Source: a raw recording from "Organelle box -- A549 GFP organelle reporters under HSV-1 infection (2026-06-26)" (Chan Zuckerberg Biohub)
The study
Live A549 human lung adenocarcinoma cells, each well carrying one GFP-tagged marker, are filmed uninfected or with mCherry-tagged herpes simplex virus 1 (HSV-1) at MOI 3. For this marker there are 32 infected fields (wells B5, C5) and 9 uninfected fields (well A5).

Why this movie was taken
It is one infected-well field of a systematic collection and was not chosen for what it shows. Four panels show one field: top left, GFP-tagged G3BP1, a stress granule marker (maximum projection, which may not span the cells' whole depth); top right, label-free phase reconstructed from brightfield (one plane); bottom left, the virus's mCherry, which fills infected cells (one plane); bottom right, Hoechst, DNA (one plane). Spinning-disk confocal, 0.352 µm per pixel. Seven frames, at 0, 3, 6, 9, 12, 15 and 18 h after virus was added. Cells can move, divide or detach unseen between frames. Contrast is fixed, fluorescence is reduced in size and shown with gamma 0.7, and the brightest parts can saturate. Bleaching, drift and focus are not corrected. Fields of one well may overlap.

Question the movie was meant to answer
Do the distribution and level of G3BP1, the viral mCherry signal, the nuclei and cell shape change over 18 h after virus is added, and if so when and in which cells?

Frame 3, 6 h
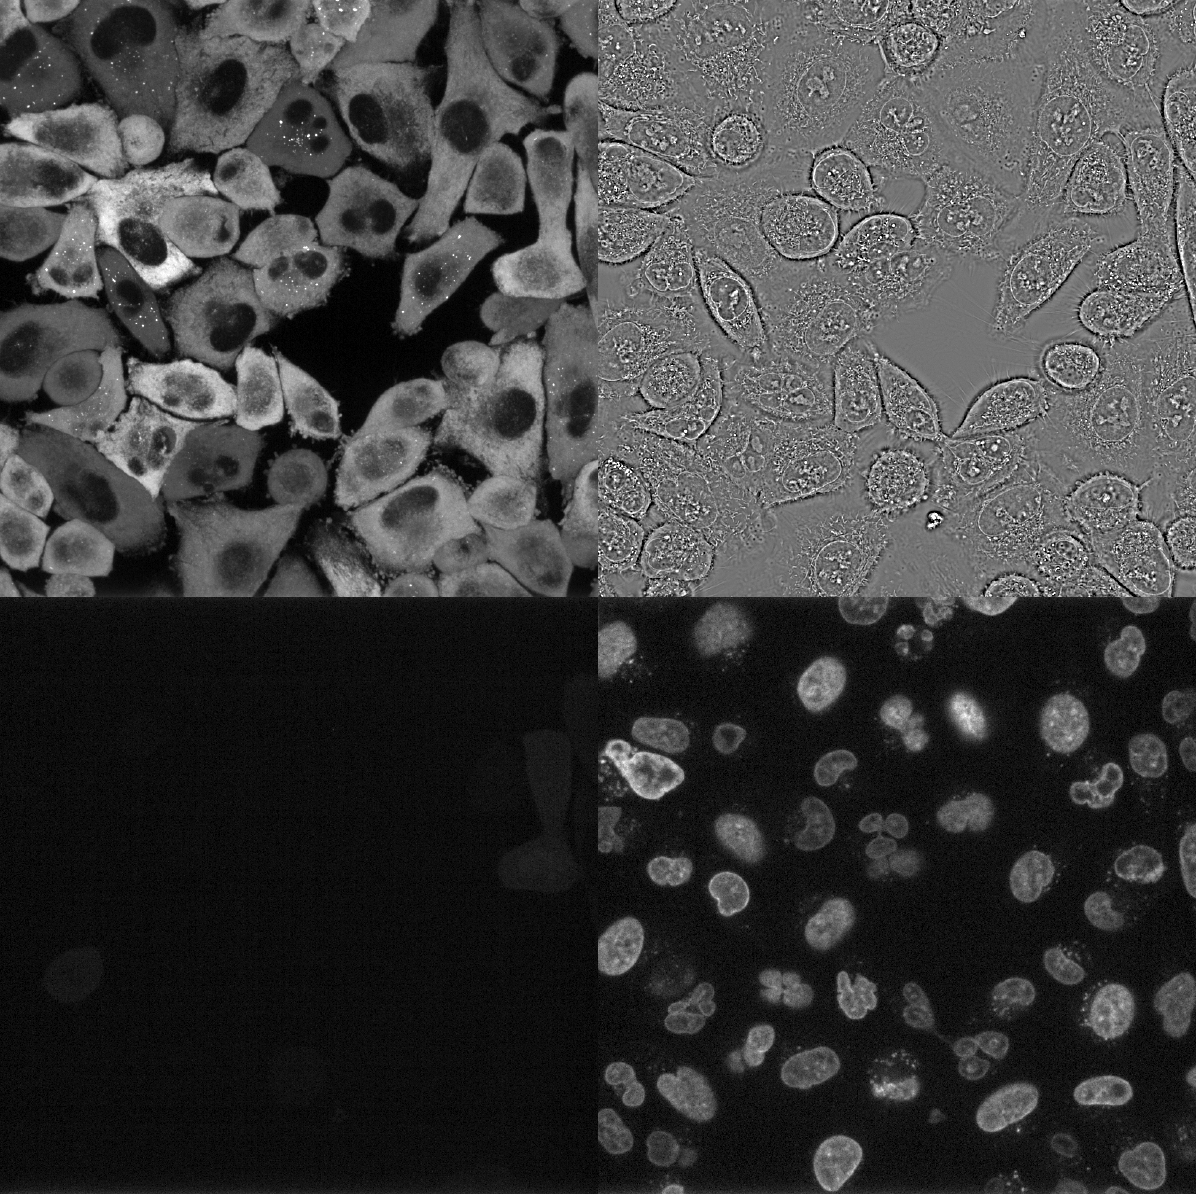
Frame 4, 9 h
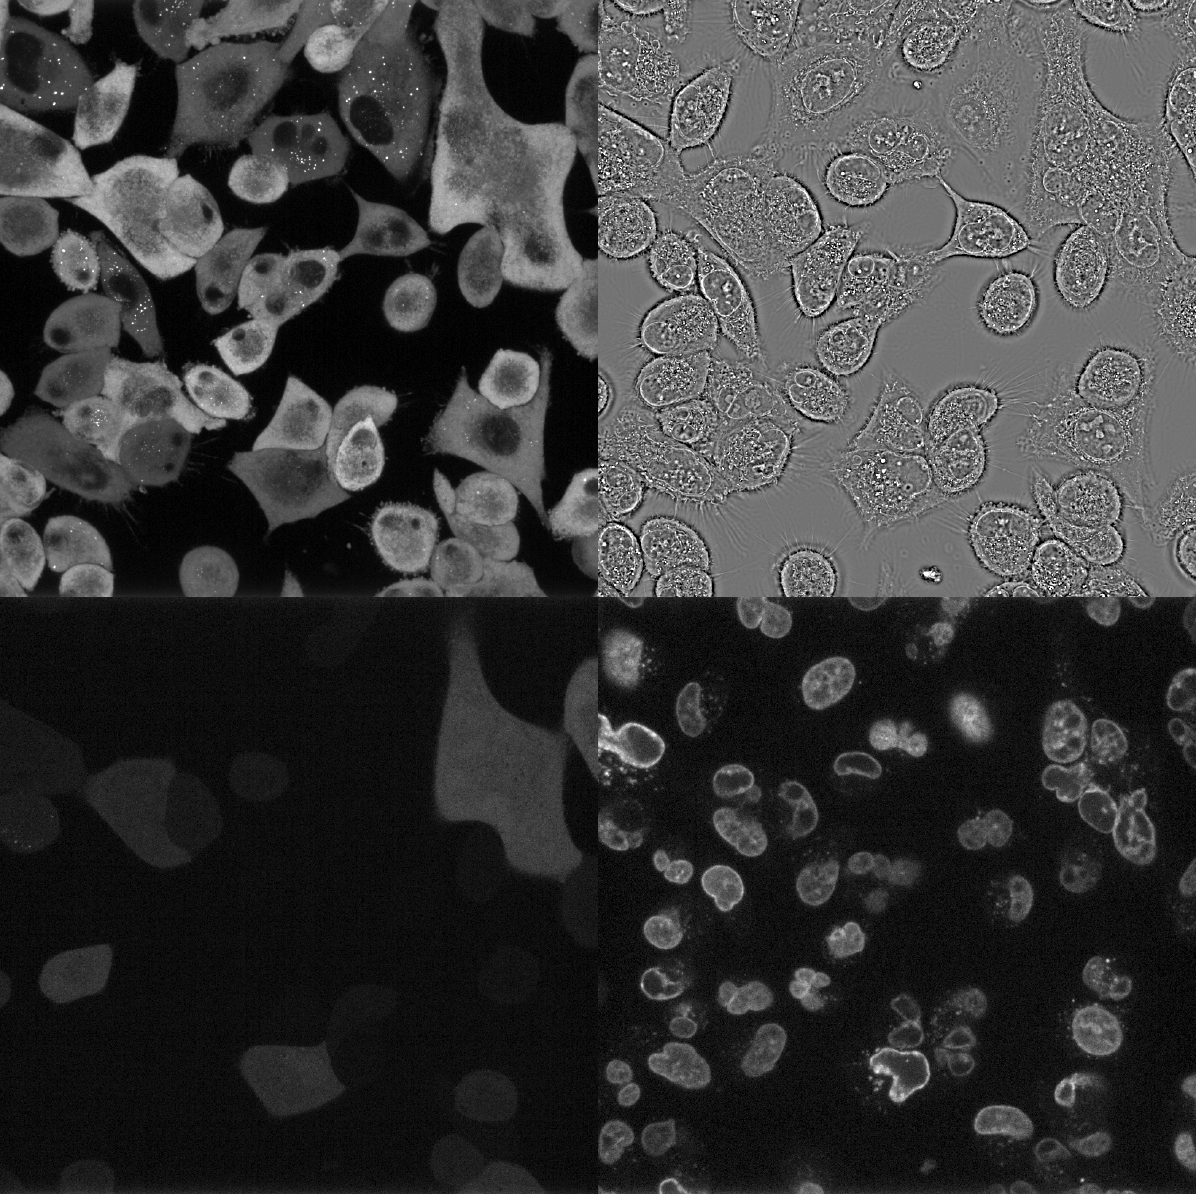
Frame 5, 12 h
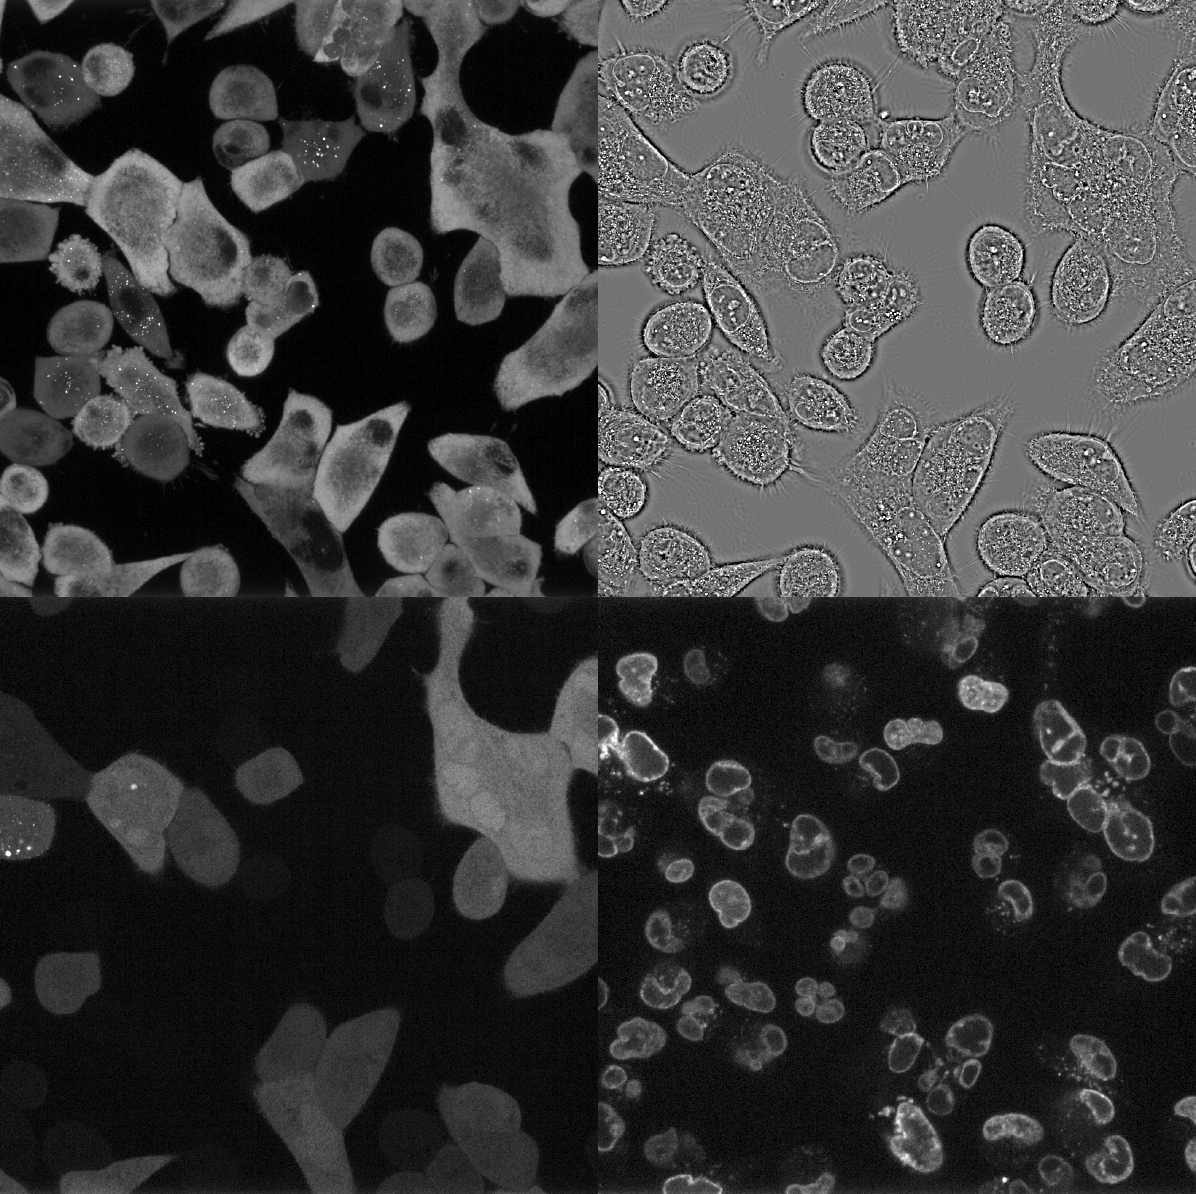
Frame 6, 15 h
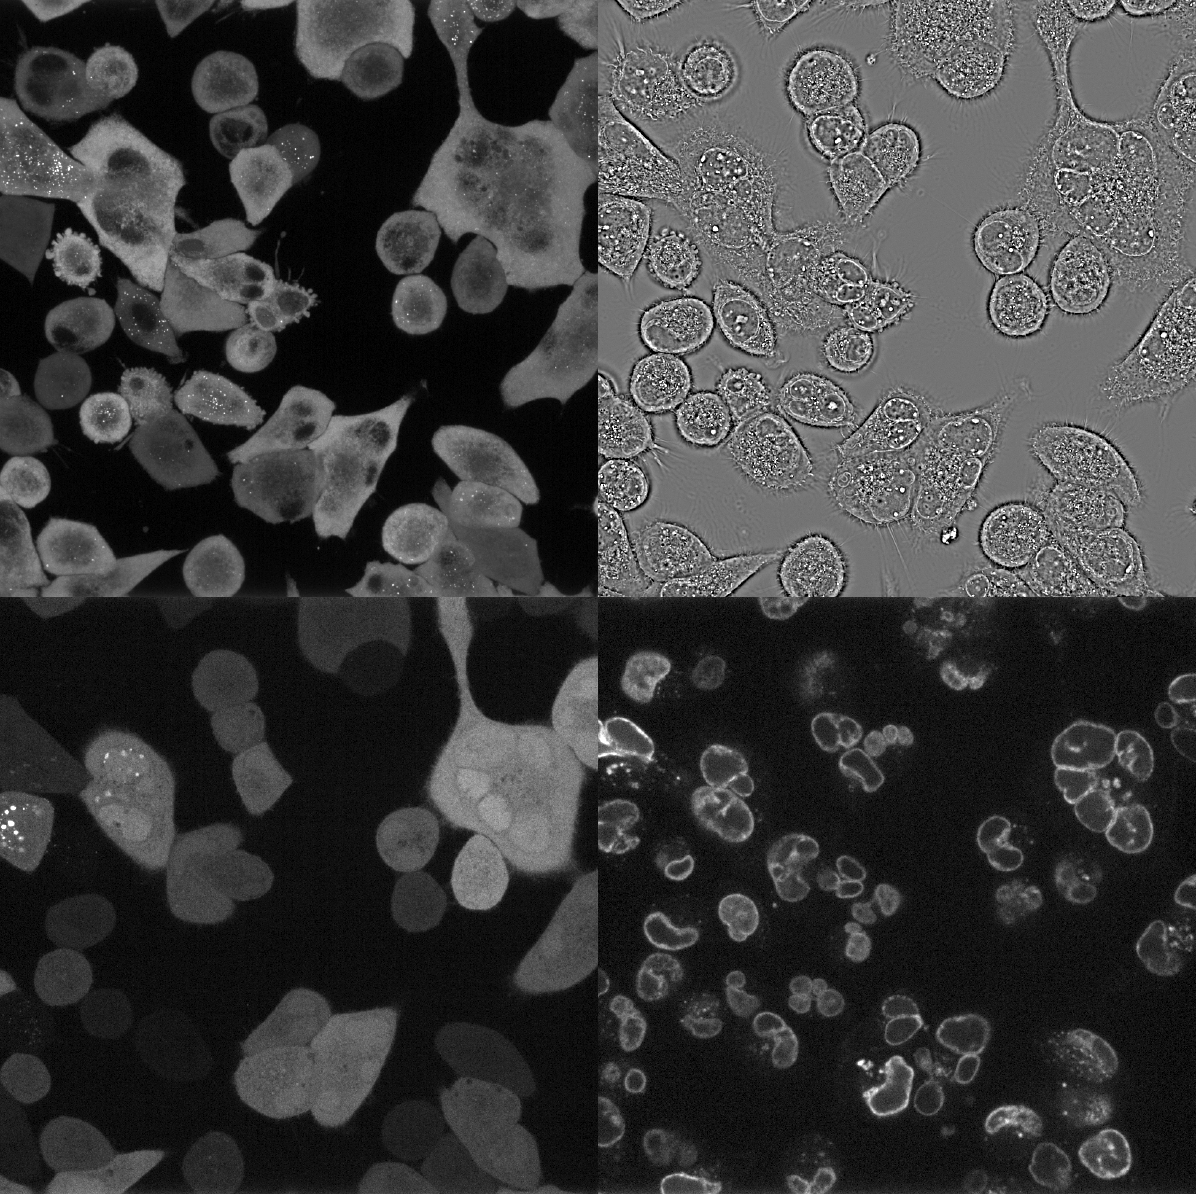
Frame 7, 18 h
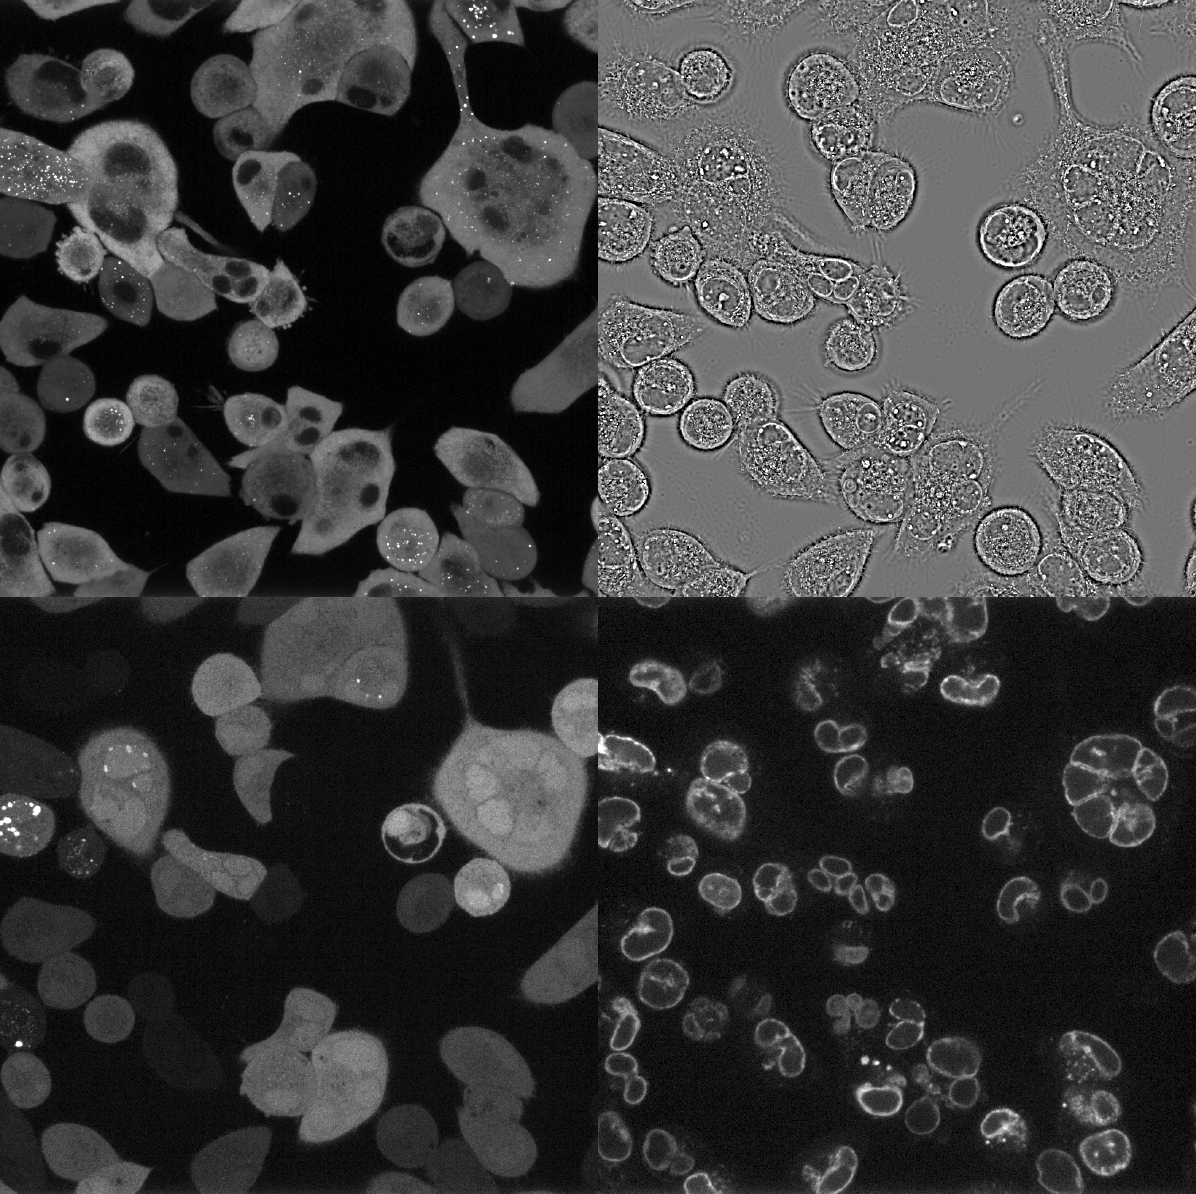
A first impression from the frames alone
G3BP1 puncta appear late in a strongly infected syncytium and start in one arm. The syncytium stayed essentially diffuse from 9 to 12 h while mCherry rose. At 15 h G3BP1 puncta clustered in its upper arm, and by 18 h many small ones were scattered through the body (about ten, then about forty in the earlier count), without mCherry counterparts. HSV-1 antagonists such as vhs, Us11 and ICP34.5 are expected to suppress granules, so late puncta at high viral expression suggest that suppression fails late or that G3BP1 aggregates independently of translation arrest. The start in the arm being drawn into a stalk suggests a local trigger such as thinning, mechanical stress or local RNA concentration, but one three-hour step cannot separate local nucleation from a cell-wide onset.

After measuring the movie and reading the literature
Late G3BP1 specks in one herpes-fused giant cell
In one giant fused cell strongly expressing the herpesvirus marker, small dots of the stress-granule protein G3BP1 were clear in a thin arm at 15 h and throughout the cell by 18 h, but such dots appear earlier in dimmer cells, and seven other fused cells showed at most weak late gains.

The tests that would name these puncta or their cause (poly(A), eIF3, TIA1, RNase L, phospho-eIF2alpha, perturbation, fast 3D imaging) cannot be run on this record, and repetition is weak: none of seven other multinucleate cells clearly repeats the finding. This is one cell.

HSV-1 normally restrains stress granules: vhs and Us11 are described as blocking PKR, and vhs-defective virus triggers granules. A strongly infected cell gaining G3BP1 puncta late is therefore of some interest.

The observation holds. The cell has five main nuclei from 9 h, and its mCherry rises from 33 to 92 by 15 h, then plateaus. Puncta, with negative-peak counts after the slash, number 14/8, 9/2, 8/4 and 43/4 in the body at 9, 12, 15 and 18 h, and 1/0, 4/0, 14/0 and 8/2 in the arm. Test spots are recovered 97% in the body at 15 h, so the arm led. Weaker arm spots were present from 9 h, so the onset there is less sharp than described.

The G3BP1 image is a maximum projection, which favours bright noise; negative peaks may understate that, and reduction, 8-bit display and saturation limit size and brightness. These cannot easily make the body's >30-unit count jump from 2 to 24 between frames. They could matter for the arm: its projection is wider than its mCherry slice and a puncta-rich cell touches it, so overlap is not excluded. A trigger by thinning is untested.

Context makes it more ordinary. A low-mCherry neighbour has bright puncta at 9 h. In four of four infected movies net density is lower in the highest mCherry bin than the lowest, though intermediate bins are not ordered. From 12 to 18 h the highest bin rises in three of four (2.0 to 10.4, 1.8 to 8.1, 2.3 to 6.2) and not in the fourth (2.5 to 2.0). Cells that already hold puncta and later gain mCherry would do the same. Of seven other multinucleate cells, four rise weakly from 15 to 18 h and three fall. A bright neighbour seems to lose its puncta by 18 h. Uninfected cells have perinuclear texture, so infection dependence is not proved.

Best reading: real late assembly of small condensates in this cell (about 65%). Whether they are stress granules or RNase L-dependent bodies, known in A549, is open. Nearest paper opened is PMC11083458; what remains new is only the arm-leading late onset in one HSV-1 syncytium. No paper accompanies the data; Burgess and Mohr 2018 could not be opened.

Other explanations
1) RNase L-dependent bodies instead of stress granules, about 40% as the identity (compatible with the best explanation). For: small G3BP1 foci known in A549 (PMC7008361); width about 0.5 um. Untested: poly(A), TIA1, eIF3, RNase L; size is sampling-limited.
2) Import from, or overlap with, a puncta-rich neighbour: about 30% for the 15 h arm, 10% for the body. For: such a cell touches the arm at 15 and 18 h and the GFP footprint exceeds the mCherry slice. Against: no added nucleus in view; puncta scattered through the body.
3) Projection depth or change of cell shape: about 10%. For: the projection may not span the cell, which rounds up by 18 h. Against: injected spots are recovered, but injection cannot test depth outside the stack.
4) Lysosomal or autofluorescent granules: about 10%. For: Hoechst clump beside the 15 h arm cluster; weak mCherry excess in the 18 h arm. Against: no Hoechst excess at testable puncta, none in the 18 h arm. Most body puncta lie too near nuclei to test.
5) Falling diffuse G3BP1: about 3%. Against: absolute amplitude rises from 15 to 18 h while body median is 65.0 and 64.1.

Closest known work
Nearest opened: PMC11083458: alphaherpesvirus vhs proteins and G3BP1/poly(A) granules; cites granules in vhs-knockout infection via dsRNA and PKR. Same: G3BP1 granules and HSV translational control. Differs: ectopic expression, fixed cells, HSV-1 vhs itself gives no granules, no syncytia or timing. Left as new: only a late, arm-leading onset in one HSV-1 syncytium.
PMC6513825 (opened): review; HSV-1 vhs and Us11 block PKR, vhs-defective virus triggers granules. 
PMC7008361 (opened): small G3BP1 RNase L-dependent bodies in A549 and U-2 OS; poly(I:C), not HSV-1. 
PMC8976915 (opened): small G3BP1 granules in bystander cells of calicivirus infection; here the cell is strongly infected. 
PMC12011305 (opened): PKR/eIF2alpha arrest in HSV-1 infection without ADAR1, including A549; no granules in the passages read. 
PMC13556964 (opened): review of syncytium-forming HSV-1; no match for stress granule, G3BP or eIF2. 
PMC6052315 (Burgess and Mohr 2018): could not be opened.

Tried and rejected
A looser detector (relative contrast >0.25) gave 41, 32, 62, 79 puncta at 9-18 h, mixing texture, edges and neighbours; replaced by absolute amplitude with negative peaks. An excess of Hoechst at body puncta (11.0 against 5.0 +- 2.3 at 15 h, 8.2 against 4.4 +- 1.5 at 18 h) was not interpretable near nuclei; away from nuclei none remains at 18 h, but only 13 of 38 puncta could be tested there and 0 of 8 at 15 h. Whole-field comparison with uninfected wells is dominated by perinuclear texture (negative peaks often a third or more of the count), so infection dependence was not established. Outlines of other multinucleate cells are hand-drawn and approximate, and their >20 counts lack a negative control. A check gave no output and is not used.

